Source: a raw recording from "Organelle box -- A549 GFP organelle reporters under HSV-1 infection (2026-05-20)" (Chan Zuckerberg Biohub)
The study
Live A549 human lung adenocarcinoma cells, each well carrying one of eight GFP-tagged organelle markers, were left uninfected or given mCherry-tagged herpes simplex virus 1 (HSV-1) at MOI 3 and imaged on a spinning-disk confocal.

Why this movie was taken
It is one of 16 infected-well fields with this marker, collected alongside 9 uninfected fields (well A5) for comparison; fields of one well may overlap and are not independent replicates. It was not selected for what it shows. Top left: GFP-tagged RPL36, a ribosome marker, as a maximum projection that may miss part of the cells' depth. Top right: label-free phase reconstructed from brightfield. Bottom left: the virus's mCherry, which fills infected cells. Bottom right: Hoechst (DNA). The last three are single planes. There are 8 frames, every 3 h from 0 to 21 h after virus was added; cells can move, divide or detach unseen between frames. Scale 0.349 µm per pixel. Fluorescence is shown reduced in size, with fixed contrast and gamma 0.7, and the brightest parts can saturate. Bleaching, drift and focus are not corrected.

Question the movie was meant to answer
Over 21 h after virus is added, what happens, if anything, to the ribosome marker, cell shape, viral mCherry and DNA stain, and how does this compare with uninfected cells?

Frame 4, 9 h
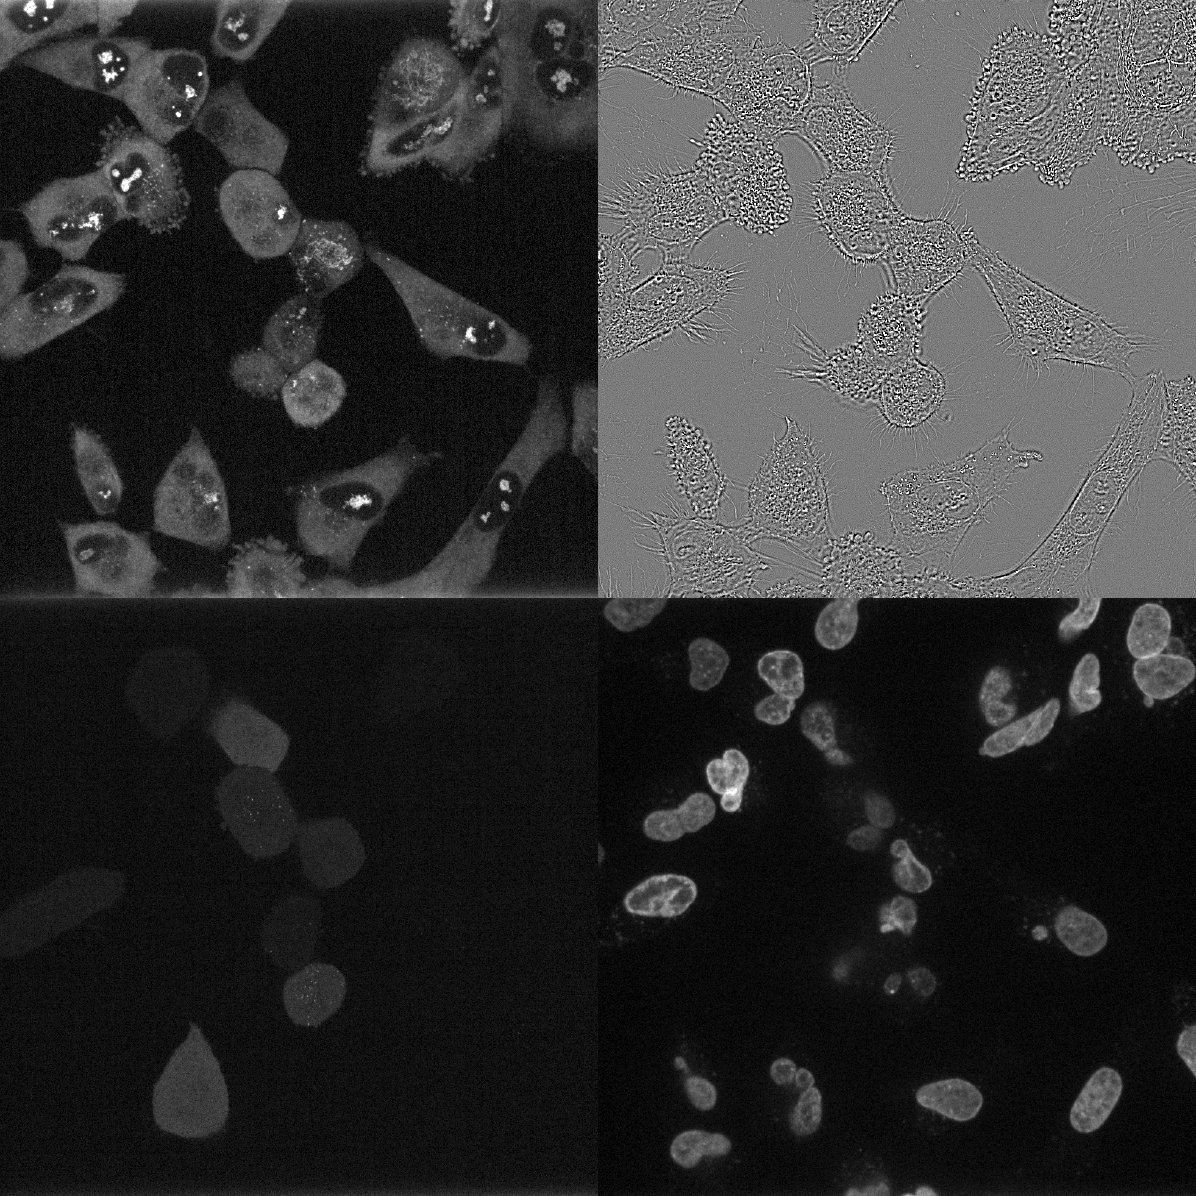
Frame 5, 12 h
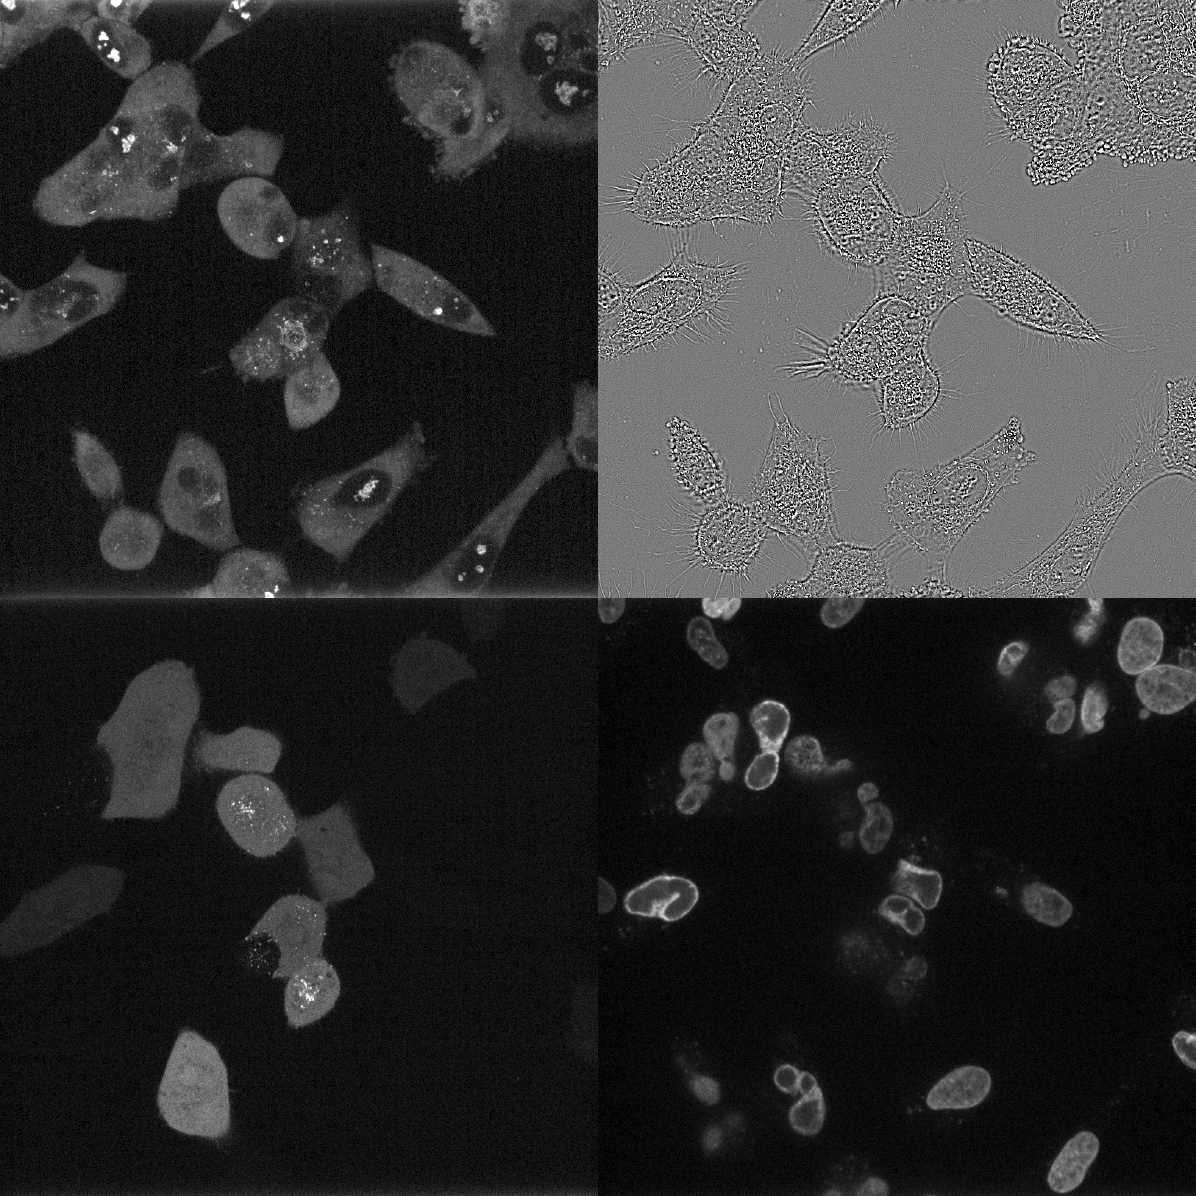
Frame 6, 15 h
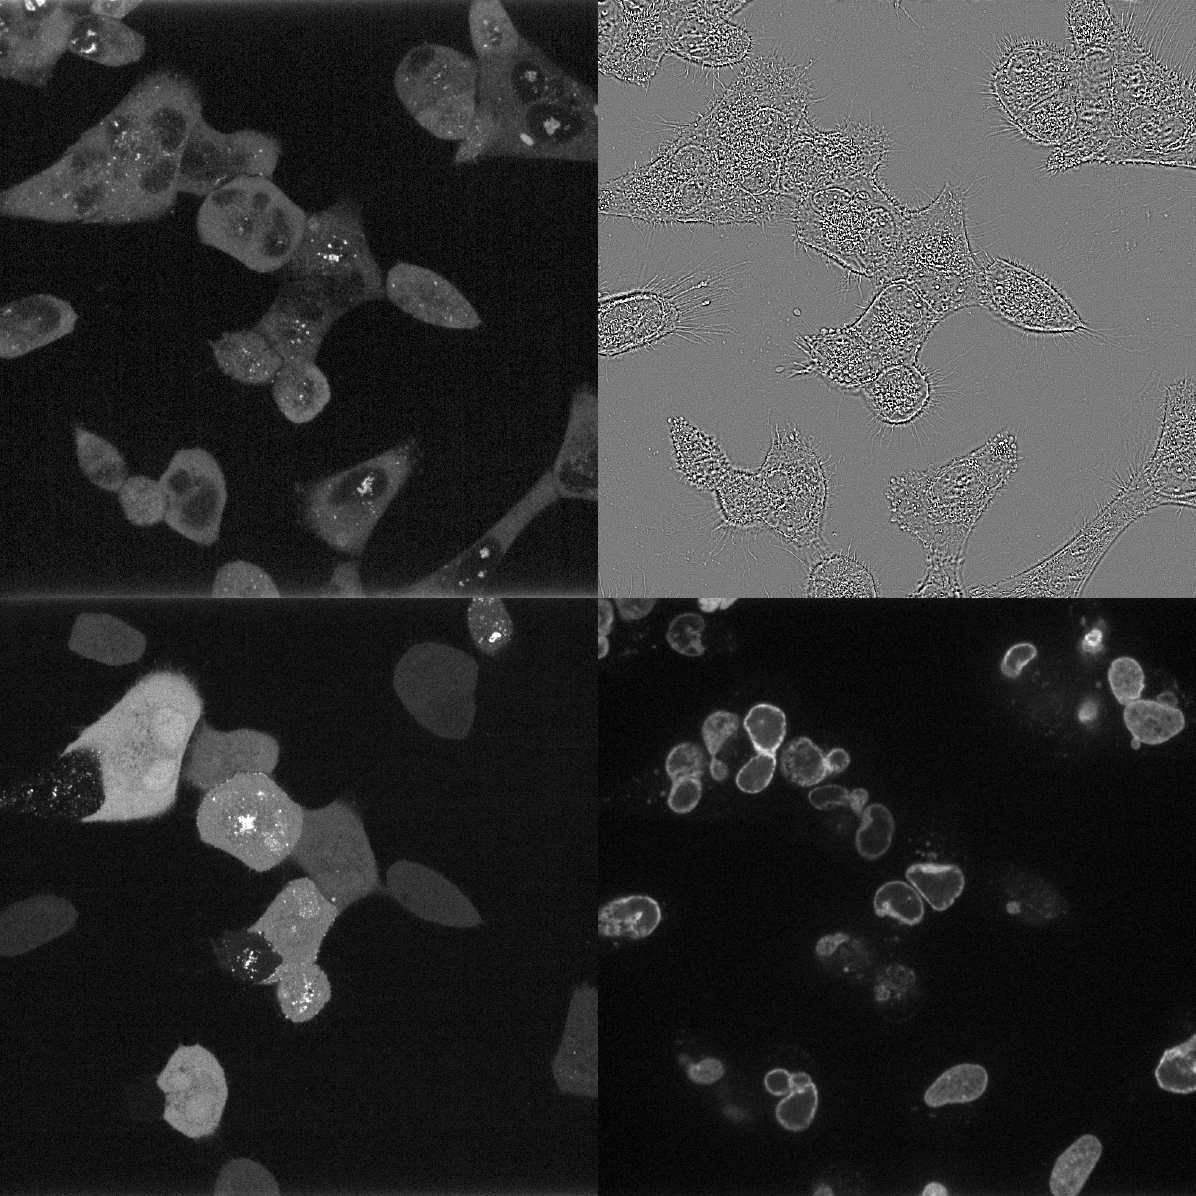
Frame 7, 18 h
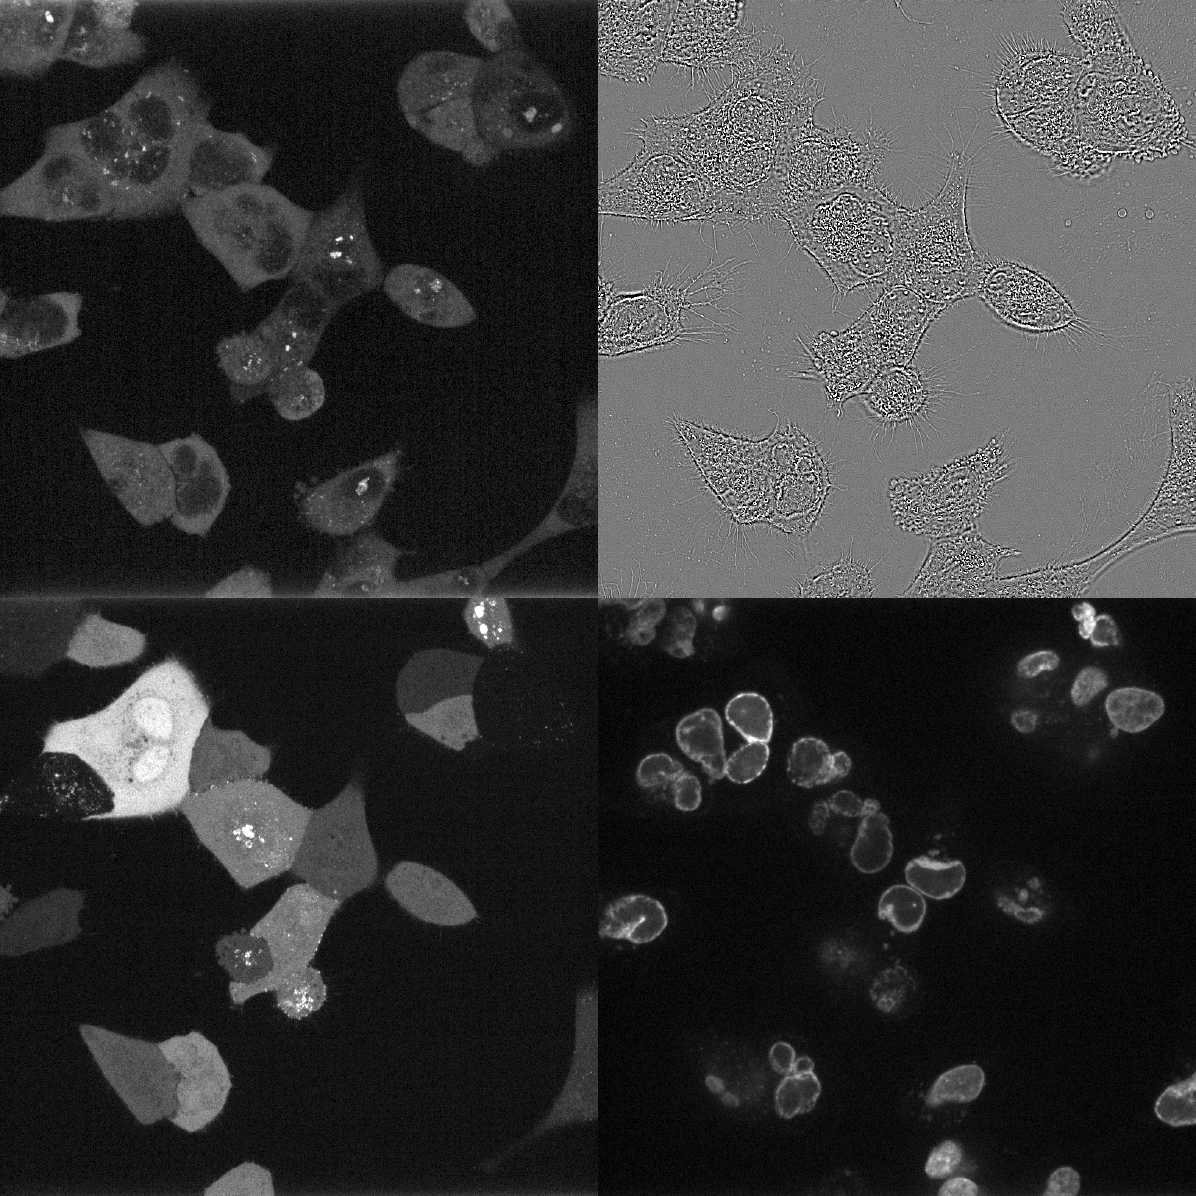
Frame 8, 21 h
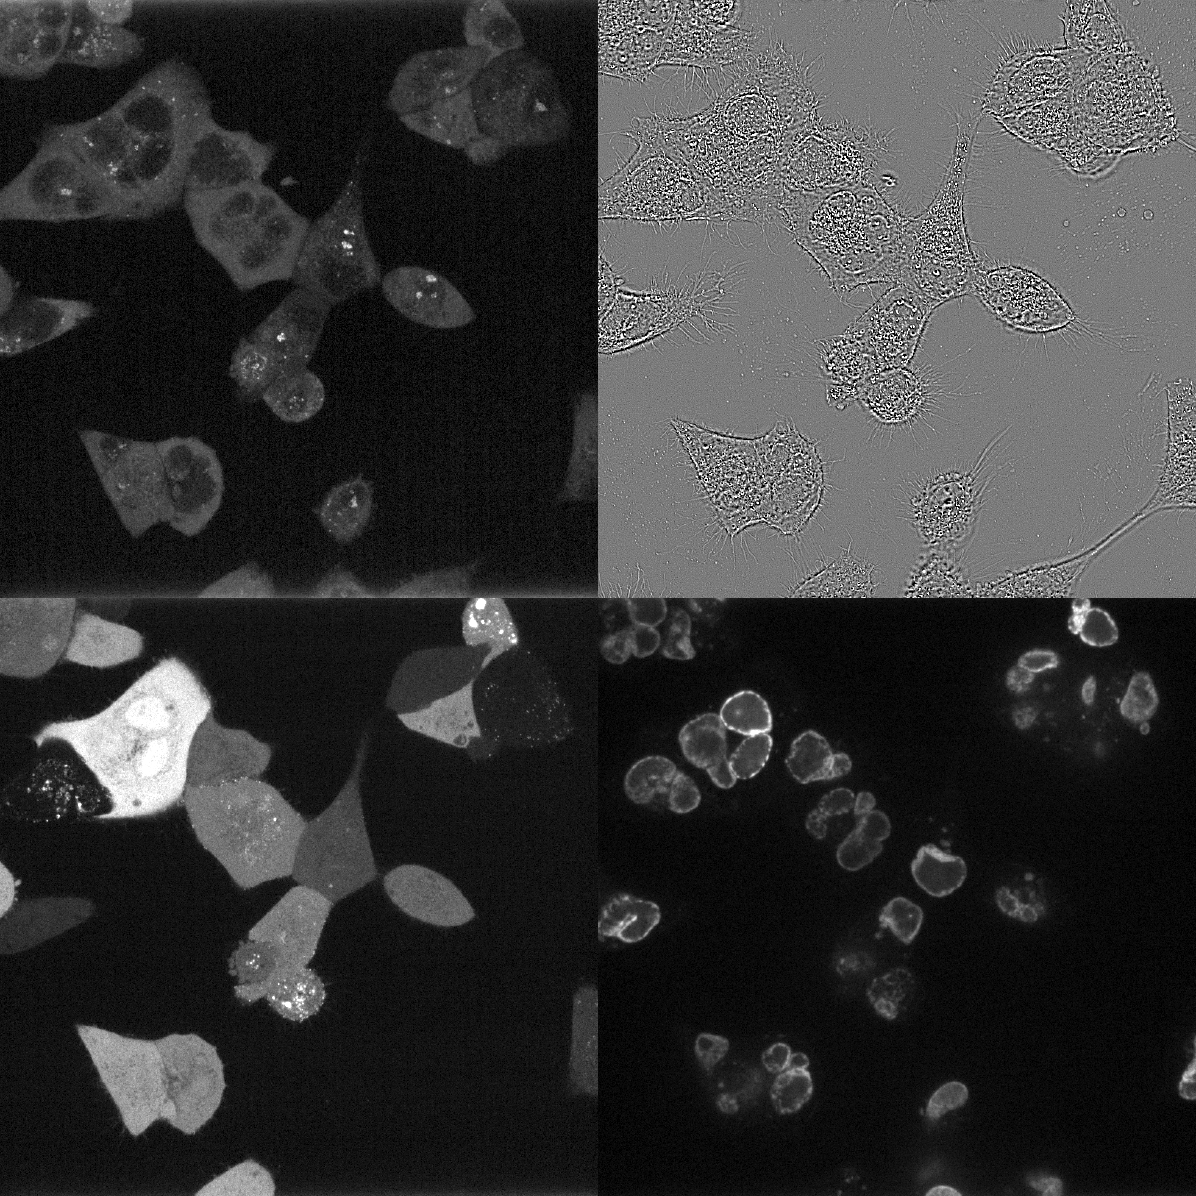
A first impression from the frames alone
A cell with rimmed chromatin stays without clear diffuse mCherry for hours while carrying many puncta. The cell carries mCherry puncta from 12 h and more at 15 h, and its Hoechst is thinned toward a rim by 18 h, yet no diffuse signal is clear by 21 h. Its neighbour's border wraps closely around it without mixing. It could hold a replicating genome with a silent or lost reporter, be an early or abortive infection, or be reacting to ingested material. Puncta could be virus, endosomes holding engulfed cytoplasm (mCherry survives lysosomal acidity well) or surface debris. It is a useful counterexample to treating mCherry-negative cells as uninfected.

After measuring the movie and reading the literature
Speckled, rimmed cell is not clearly reporter-negative
One cell beside a bright herpes-infected multinucleate body fills with red specks while its DNA moves to the nuclear rim; a faint red haze between the specks means it cannot be called reporter-negative, and it is most likely a late or weakly reporting infected cell that has also taken up red material, though neither its infection nor the uptake was tested.

Three tests the claim needs cannot be run: viral staining, a lysosome marker, and depth in the mCherry channel. What follows concerns one A549 cell at the left edge of an HSV-1 field, wrapped by a bright multinucleate mCherry body. That body probably formed by 12 h from two neighbours (inferred across a 3 h gap).

Most of the description holds. The cell has no puncta at 9 h, 7 at 12 h and 34-44 from 15 h, against 0-2 on nearby ground. They do not follow GFP or Hoechst. The rimmed nucleus lies in the dark cell. Rimming begins earlier than stated: one lobe reads 1.29 at 12 h and 1.86 at 18 h, where under 1% of 408 uninfected readings pass 1.25. The other lobe ends at only 1.26.

Absence of diffuse reporter is not established. Away from puncta the cell is about 2-4 units above matched ground at 12 h and 9-19 at 15-21 h, against -0.1 to +1.3 in cells without virus signal. This haze is not purely the cell's own reporter: at 18 h it falls from 20 to 9 units with distance from puncta, and it is stronger over the nuclei, where puncta cluster. A remainder of about 9-20 units exceeds the 0-4 unit ground mismatch, but out-of-focus light is not excluded.

Comparison cells favour an ordinary reading. One puncta-free rimmed cell in B5_11, also hugged by a syncytium, shows an even haze of 17-25 units. Among dim nuclear readings 7 of 25 at 18 h and 5 of 18 at 21 h are rimmed, and 2 of 6 and 3 of 7 dim punctate readings are unrimmed. Two of two other punctate cells followed later gained diffuse signal. Against this, haze in the finding cell barely rises after 15 h, and puncta precede haze clearly in none of the three cells.

I commit, at about 50%, to a late or weakly reporting infected cell that also carries acquired mCherry; infection and uptake are inferred. A silent reporter and a stressed or abortive cell each remain near 15%. Puncta over or inside the nucleus, or made by the cell itself, remain open.

There is no source paper. Variable HSV-1 reporter expression (PMC6570482), chromatin marginalisation (PMC6832731) and transfer of HSV-encoded fluorescent protein (PMC5142513) are published. Only the combination in one cell is new. The practical lesson is modest: neither a dark appearance at fixed contrast nor puncta alone settles infection status.

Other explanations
1. Replicating genome with silent or lost reporter (about 15%). For: strong rim, near-flat haze partly explained by puncta. Against: haze remains 9-20 units above ground at 8-12 px from puncta at 18-21 h, more than the 0-4 unit ground mismatch, though out-of-focus puncta or an overlapping bright sheet could give it. 2. Uninfected or abortive cell, rimmed by stress or early death (about 15%). For: such rimming is described in pre-apoptotic cells (PMC6832731). Against: rim >1.25 in under 1% of uninfected readings; cell stays attached for 9 h; but control cells were not stressed by a neighbour. 3. Other or mixed causes make up the rest (about 20%), including puncta that are the cell's own mCherry in autolysosomes or at virus assembly sites. This is not excluded, since a small haze coexists with the first puncta. 4. Puncta above the cell or inside the nucleus: not excluded; 73-83% of punctum pixels lie in the nuclear outline at 18-21 h against 42-53% of the area, which speaks against purely cytoplasmic vesicles unless they lie over the nucleus. 5. Rim belonging to the bright body: not supported. 6. Bleed-through as source of puncta: refuted.

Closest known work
Nearest opened: PMC6570482 (passages read): HSV-1 ICP4-YFP live imaging and single-cell RNA; abortive reporter-negative cells, about 100-fold range in reporter, later onset peaks at 8 and 11 h attributed to probable secondary infection. Same: late, weak, variable reporter. Differs: ICP4 fusion, fibroblasts; passages read do not mention puncta or rimmed DNA in dim cells. PMC6832731 (passages read): chromatin marginalises as replication compartments grow; same sign, but in viral-marker-positive cells. PMC5142513 (passages read): HSV-encoded eGFP moves from infected to uninfected mesothelioma cells by nanotubes; same kind of transfer, different route, no rim. PMC11915793 (passages read): vesicles and light particles act on bystander cells. Abstracts only: PMC3931630 (mCherry derivatives as tags in lysosomes), PMC5378911, PMC5742154. What is left as new: only the combination in one cell (rimmed DNA, puncta, faint haze), unexplained.

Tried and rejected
Rim index as an infection classifier: rejected as weak. At 12-15 and 18-21 h only 50% and 38% of the brightest mCherry nuclei exceed 1.15, against about 5% of uninfected readings; 3 h and 6 h main-movie nuclei, before mCherry, already reach 1.20-1.29. The second punctate cell in the main movie reads 1.31-1.42 before puncta, 1.36 at 18 h and 1.09 at 21 h, so my earlier use of it as an unrimmed example is withdrawn; the automatic unrimmed readings in a check replace it. Simple background replaced by distance-matched ground because glare lifts nearby ground to 32 at 21 h. Matched test gave no reading in uninfected cells (no bright body); GFP-bright versus GFP-dim areas used. Punctum-distance test weakened the diffuse claim. Raw data handling: mCherry and Hoechst are single planes, so projection did not create the puncta, rim or haze, but a single plane can mix out-of-focus light and hides depth; GFP is a maximum projection and may mislead about outline and overlap; gamma was inverted, zero-clipped pixels are 1.5-3.4%, the bright neighbour saturates in places; 3 h gaps mean cell identity between 9 and 12 h rests on position and the bilobed nucleus. Not possible here: z position, pH, viral markers.

